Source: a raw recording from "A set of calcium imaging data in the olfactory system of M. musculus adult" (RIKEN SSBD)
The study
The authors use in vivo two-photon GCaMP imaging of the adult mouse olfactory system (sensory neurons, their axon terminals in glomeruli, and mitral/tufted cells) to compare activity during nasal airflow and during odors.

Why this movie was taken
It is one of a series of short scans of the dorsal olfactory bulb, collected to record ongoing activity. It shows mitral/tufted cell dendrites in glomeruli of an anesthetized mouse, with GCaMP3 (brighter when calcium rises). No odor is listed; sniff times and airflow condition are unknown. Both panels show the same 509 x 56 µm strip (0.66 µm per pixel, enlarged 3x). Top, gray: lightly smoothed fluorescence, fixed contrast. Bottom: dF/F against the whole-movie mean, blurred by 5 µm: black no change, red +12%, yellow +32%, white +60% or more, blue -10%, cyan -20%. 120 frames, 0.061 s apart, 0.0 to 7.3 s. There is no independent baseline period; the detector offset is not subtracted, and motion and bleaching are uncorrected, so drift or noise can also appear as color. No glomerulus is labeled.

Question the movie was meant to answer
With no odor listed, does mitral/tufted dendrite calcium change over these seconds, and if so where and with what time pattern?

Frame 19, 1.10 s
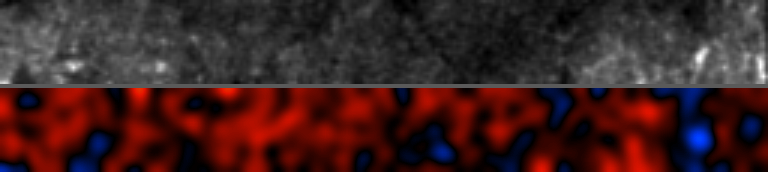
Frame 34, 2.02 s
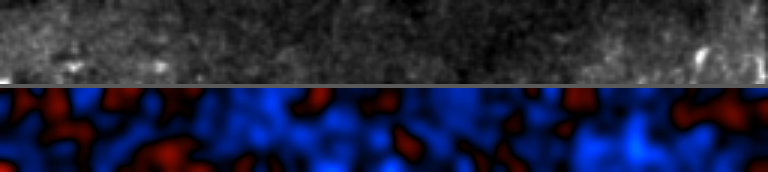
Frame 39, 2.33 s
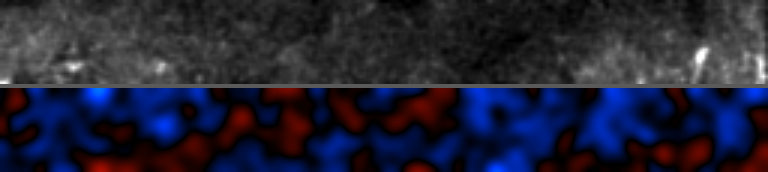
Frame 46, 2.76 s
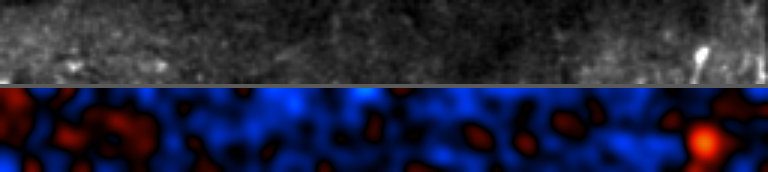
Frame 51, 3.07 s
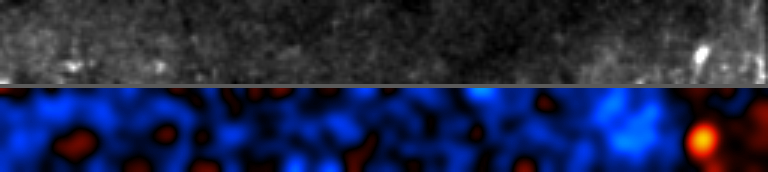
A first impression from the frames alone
One putative glomerulus scarcely follows the rhythm yet shows large solitary calcium transients. Seen: the patch rises by about 7% at 1.4 s, 4% at 2.4 s, 13% at 4.4 s and 8% at 5.5 s. Some of these rises outlast or exceed the surroundings, most clearly at 4.54 s when most other neuropil is at or below its mean. It then stays low through whole rhythmic cycles elsewhere (2.88, 3.31, 6.26 s). Its borders coincide with brighter neuropil. Inference: tufts of one glomerulus ignite together, through occasional sensory input amplified by tuft-to-tuft excitation, while airflow drive to it is weak. Simultaneous glomerulus-wide events without odor, beside rhythm-following neighbours, are not explained by the background.

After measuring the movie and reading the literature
One glomerulus ignores breathing rhythm, brightens alone
In one seven-second scan of an anesthetized mouse with no listed odor, one glomerulus-sized patch of output-neuron dendrites barely followed the breathing-rate flicker of its neighbors and brightened as a unit, at least two times while they did not.

First the limits. This is one patch in one seven-second scan: 1 of 11 territories in three strips shows the full pattern. The tests that would identify a cause, namely a presynaptic channel, a breathing trace, nasal or receptor block and a red reference, cannot be run on these files.

Mitral and tufted cells send tufts into glomeruli, each fed by one type of sensory neuron. With no listed odor, the left three quarters of the strip flicker at about 2.7 Hz, presumably breathing. Flicker phase differs between territories, so it is not a common optical artefact. A patch about 70 um wide has only 2-3% of its power in this band, against 53-73% to its left, and a quarter of their absolute amplitude. It is not the only non-follower: the strip's right end also lacks the rhythm.

The patch rises five times. Two rises, +27% at 4.42 s and +17.5% at 5.52 s, are clearly larger than anything next to it; a third, +8% at 2.45 s, is small. Those at 1.41 and 6.5 s coincide with above-average neighbors, and a neighbor peaked two frames before the 5.52 s rise. At 4.42 s all 110 of the patch's 5 um tiles are up, against half outside, so patch averaging did not create it. Sub-tile lags are below one frame.

Movement is the main artefact to weigh. Shifts estimated inside the patch correlate with its brightness at -0.45, unlike control windows, and explain 20% of its variance. Yet a 0.5 um shift changes its brightness by only 1%, and the rises survive regression. Shifts measured outside it explain 3%. Axial movement is unmeasured.

Replication is weak. Movie 36 has a slow, nearly rhythm-free territory with rises up to 8%; movie 20 has slow territories that keep some rhythm. Neither shows the full pattern, and the same patch could not be found again.

A glomerulus whose tufts share ongoing events fits best. That the tufts excite one another is untested; sensory input, external tufted bursts and stray odor would look the same.

The source, probably Iwata and colleagues 2017, could not be read. PMC13116878 cites it for airflow responses in mitral dendrites of about 80% of glomeruli, implying non-followers. PMC8059884, the nearest paper opened, reports odor-free glomerular transients in glutamate and mitral/tufted calcium. What remains is one clear example of known physiology.

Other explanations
1) Local focus or tissue movement: about 5%. For: patch-local y-shift correlates at -0.45 and explains 20% with its companions, unlike five control windows; texture correlation falls to 0.96; no red channel. Against: a 0.5 um shift gives only about 1% brightness change, rises survive regression, outside motion explains 3%, edges are territorial. Uneven brightening can itself bias the local shift estimate (inference). Axial movement is not measured.
2) Unlisted odor or room odor reaching this glomerulus: about 10%, not excludable without stimulus traces. For: short transients in one glomerulus. Against: irregular timing and size (1.41, 2.45, 4.42, 5.52 s).
3) Rises are breathing cycles that stand out: about 5% for all of them. For: 1.41 and 6.5 s coincide with neighbor peaks, and a weak ripple remains. Against: at 4.42 s neighbors lie at their 41st-70th percentile, at 5.52 s at their 5th-61st. Rm peaked at +13% two frames before the 5.52 s peak, so that event could be a delayed response.
4) Neighbor rhythm is an additive artefact missing the patch: under 2%. Against: neighbor phases differ (1.61, -0.08, 0.80 rad) at similar absolute amplitude.
5) Lateral inhibition with the bright process: not supported, r = -0.26, p = 0.43.

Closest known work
PMC8059884 (opened by passages): nearest. Dual-color imaging in a glomerulus; Fig. 6F legend and text report spontaneous transients without odor with close but imperfect match of glutamate and mitral/tufted jRGECO1a signals. Same: odor-free transients in a mitral/tufted glomerular signal. Differs: no comparison with rhythm-following neighbors in the passages read; artificial inhalation preparation. Figure itself not seen.
PMC13116878 (opened by passages): awake mice, glomerulus-specific basal activity, ongoing fluctuations (Fig. S3), similar activity within a glomerulus, dependence on sensory spiking and airflow. Differs: mixed cell types, Twitch-2B, awake, 4-7.8 Hz.
PMC5179112 (search abstract only): respiration-locked mitral/tufted firing without odor; covers the rhythm.
PMC7244196 (search abstract only): synchronous infra-slow ensembles in the accessory bulb; different structure, slower.
Left as new: only the side-by-side contrast in one patch, n = 1, probably covered by the source.

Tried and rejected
Rejected: in-plane motion as main cause, though the local shift correlation stays unexplained; additive rhythm artefact; duplicate frames or saturation; patch averaging or color display as source; inhibition by the bright process (p = 0.43); significant entrainment of the patch (p = 0.11). Narrowed: my earlier statement that both other strips repeat the behavior; with territory counts only movie 36 shows a weaker form and none the full one. Failed: strip-to-field registration (best 0.30 against next-best 0.24); one script error, rerun as a check.

